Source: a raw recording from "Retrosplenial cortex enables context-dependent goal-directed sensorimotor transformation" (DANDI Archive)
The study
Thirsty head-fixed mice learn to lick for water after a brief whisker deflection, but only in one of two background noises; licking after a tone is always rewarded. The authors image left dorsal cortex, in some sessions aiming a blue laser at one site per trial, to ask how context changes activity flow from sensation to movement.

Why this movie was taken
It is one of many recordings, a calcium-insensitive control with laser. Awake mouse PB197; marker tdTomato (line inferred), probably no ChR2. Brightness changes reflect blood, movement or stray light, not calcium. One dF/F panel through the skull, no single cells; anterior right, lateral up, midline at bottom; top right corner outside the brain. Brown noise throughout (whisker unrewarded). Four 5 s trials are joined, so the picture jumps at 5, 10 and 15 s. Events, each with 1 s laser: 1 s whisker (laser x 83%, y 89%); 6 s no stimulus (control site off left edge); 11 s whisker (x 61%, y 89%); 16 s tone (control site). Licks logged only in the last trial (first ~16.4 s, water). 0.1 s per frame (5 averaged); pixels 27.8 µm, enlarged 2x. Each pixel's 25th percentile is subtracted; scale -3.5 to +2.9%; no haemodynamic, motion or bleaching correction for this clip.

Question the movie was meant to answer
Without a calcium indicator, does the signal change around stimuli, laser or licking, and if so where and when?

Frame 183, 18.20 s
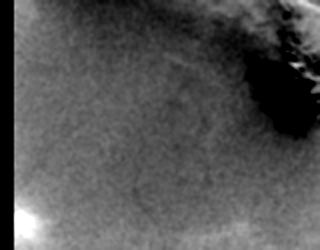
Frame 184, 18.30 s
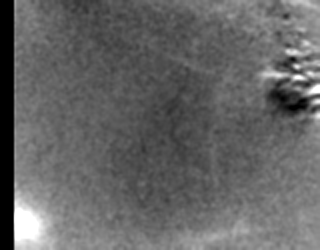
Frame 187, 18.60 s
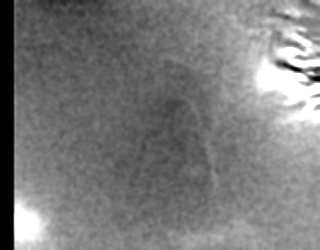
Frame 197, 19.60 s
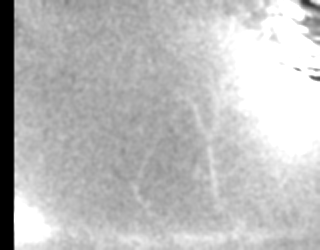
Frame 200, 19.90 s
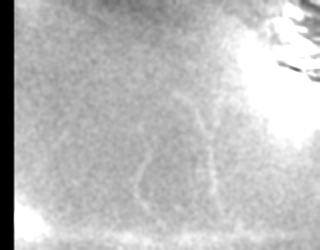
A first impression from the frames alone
Surface lines change sign at different times: one brightens while another is still dark. Seen: at 17.0 s the medial line is dark while a short line at the lateral-frontal shadow edge is faintly bright. At 18.1-18.2 s the lateral-frontal line is clearly bright and the medial line still faintly dark. The frontal line is visible at 18.3 s and strong by 18.6-18.7 s, while tissue is dim. The medial line is bright only by 19.3 s. Known: haemoglobin absorbs the light, and arteries and veins change volume on different schedules. Inference: the lines may be different vessel classes or territories emptying in sequence. A single global light change should not give opposite signs at once. Differences in shading across the field and small shifts remain alternatives, and only one lick trial shows the sequence.

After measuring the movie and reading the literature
Neighbouring brain vessels brighten and darken out of step
In one licking trial, thin vessel-like lines on a mouse's brain surface showed opposite brightness changes at once; part of this is just how each line follows general dimming of the tissue, and the rest may be veins and arteries changing blood content at different times.

The lines really do differ in sign, in the one lick trial this movie holds. In 13-14 of 14 frames at 16.9-18.2 s the medial line was darker, and the lateral-frontal line brighter, than nearby tissue; at 18.3-18.8 s the frontal line was bright and an unlisted neighbouring line dark in 6 of 6. Baseline and fitting choices did not change this.

The reader argued that one overall change cannot give opposite signs. For the headline pair that fails. Each line has its own fixed relation to tissue brightness, of either sign. Relations learned in the three no-lick trials predict the dark medial and bright lateral-frontal and short lines when tissue dims by 1-3.5%, though by extrapolation. The lateral and short lines also mirror tissue in a lick-free movie of the same mouse.

Something remains. The frontal line and its left arm stay far brighter than predicted, the medial line overshoots late, and the extra dark line stays dark; frontal and medial contrast also differ between fall and recovery at matched brightness. The frontal-before-medial order is only about 0.2 s, and the two correlate at 0.88. Movement contributes, especially to the lateral line.

Two movies of another mouse, PB195, hold three lick and five no-lick trials. A tortuous dark tree and a bright short segment exceeded every no-lick trial in three of three lick trials, though the third dark tree only narrowly (-0.31 versus -0.25). One of the three supplied the traces. All three had on-brain laser. Sinus-joining lines brightened without licks too, and their early brightening in PB195 was not seen in PB197.

Haemoglobin absorbs this light (established knowledge). My best reading of the remainder, an inference at about 55%, is veins losing blood while arteries fill. Vessel class, cause and brain movement were not measured; reflectance, raw images and jaw video are missing.

Processing: subtracting each pixel's percentile shifts the zero but not within-trial differences, and joining trials cannot act inside one trial. Clipping affects the lateral line at 17-18 s, but its contrast persists unclipped at 18.0-18.3 s. Five-frame averaging limits timing to 0.1 s; smoothing and missing registration prevent separating adjacent vessels or removing shifts.

The source paper, as searched, does not discuss vessels. The nearest known result is fast blood loss from draining and meningeal veins before arterial filling at running onset (PMC11931294). What is left is a tentative licking counterpart from four lick trials in two mice: a new case of a known kind, of modest interest, useful mainly as a caution about vessel signals in control recordings.

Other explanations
1. Passive optics (fixed line-specific gain on tissue dimming). For: predicts medial, lateral and short lines at 17-18 s; lateral and short lines track tissue inversely in a lick-free movie of this mouse (r -0.87, -0.74). Against: frontal, left-arm, late medial and dark-line residuals; hysteresis including the short line, +0.22 versus -0.09. About 65% for the headline pair, 20% for everything.
2. Displacement with licking. For: odd terms and peak drift; PB195 odd terms reach -0.46 for one line and -0.32 for the short segment. Against: mostly even profiles; dark tree odd at most 0.12. Contributing; sole cause of the remainder about 15%.
3. Focus or tilt change: could give mixed even signs at different depths; untestable here, about 10% of the remainder.
4. Laser light: off the brain here and over by 17 s, before the main remainder; PB195 lick trials all had on-brain laser at three different sites, so licking and laser are not separated there. Under 5% here.
5. Medial line as an artery beside a vein: centres differ by 1-3 display pixels; unresolved.

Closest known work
Nearest: PMC11931294 (Eyre 2025; opened). Same: haemoglobin falls fast in sinus-draining and meningeal veins at movement onset, then rises, most in arteries. Differs: running, reflectance spectroscopy with classified vessels, older mice. Left as possibly new: a similar pattern around licking in tdTomato fluorescence, 4 lick trials in 2 mice, with unclassified vessels and unequal timing.
PMC4181491 (Gao & Drew abstract; opened): most dural vessels constrict in running; pial arteries dilate fast, pial veins slowly.
PMC12119086 (opened): GFP signal follows vessel dilation and is spatially heterogeneous; names licking as a strong driver of brain movement.
PMC8285666 (opened): tdTomato controls in a whisker-lick task show midline and frontal positive signals and a visual-cortex negative signal; area maps, not vessels.

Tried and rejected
- 'Opposite signs exclude one shared tissue change' (the reader's argument and my first reading): rejected for the headline pair, because gains from trials 1-3 predict it.
- One shared gain for all lines: rejected (opposite gains; frontal, late medial and dark-line residuals).
- Motion doublets as sole cause: disfavoured by even profiles.
- Strong frontal-before-medial ordering: about 0.2 s in one trial.
- Dependence on baseline or fit: signs survive 12 of 12 variants.
- First PB195 traces were off the ridges and gave false negative even values; re-snapped on rec_16214284 trial 1 only, so the two lick trials of rec_16214287 are the independent ones. In one of these V2 dips to -0.24 at 2.5 s with odd -0.33, against a simple vein brightening.
- Right arm of the frontal Y: not separable from displaced controls late (z 1.1-1.6).
- First script failed on an import.

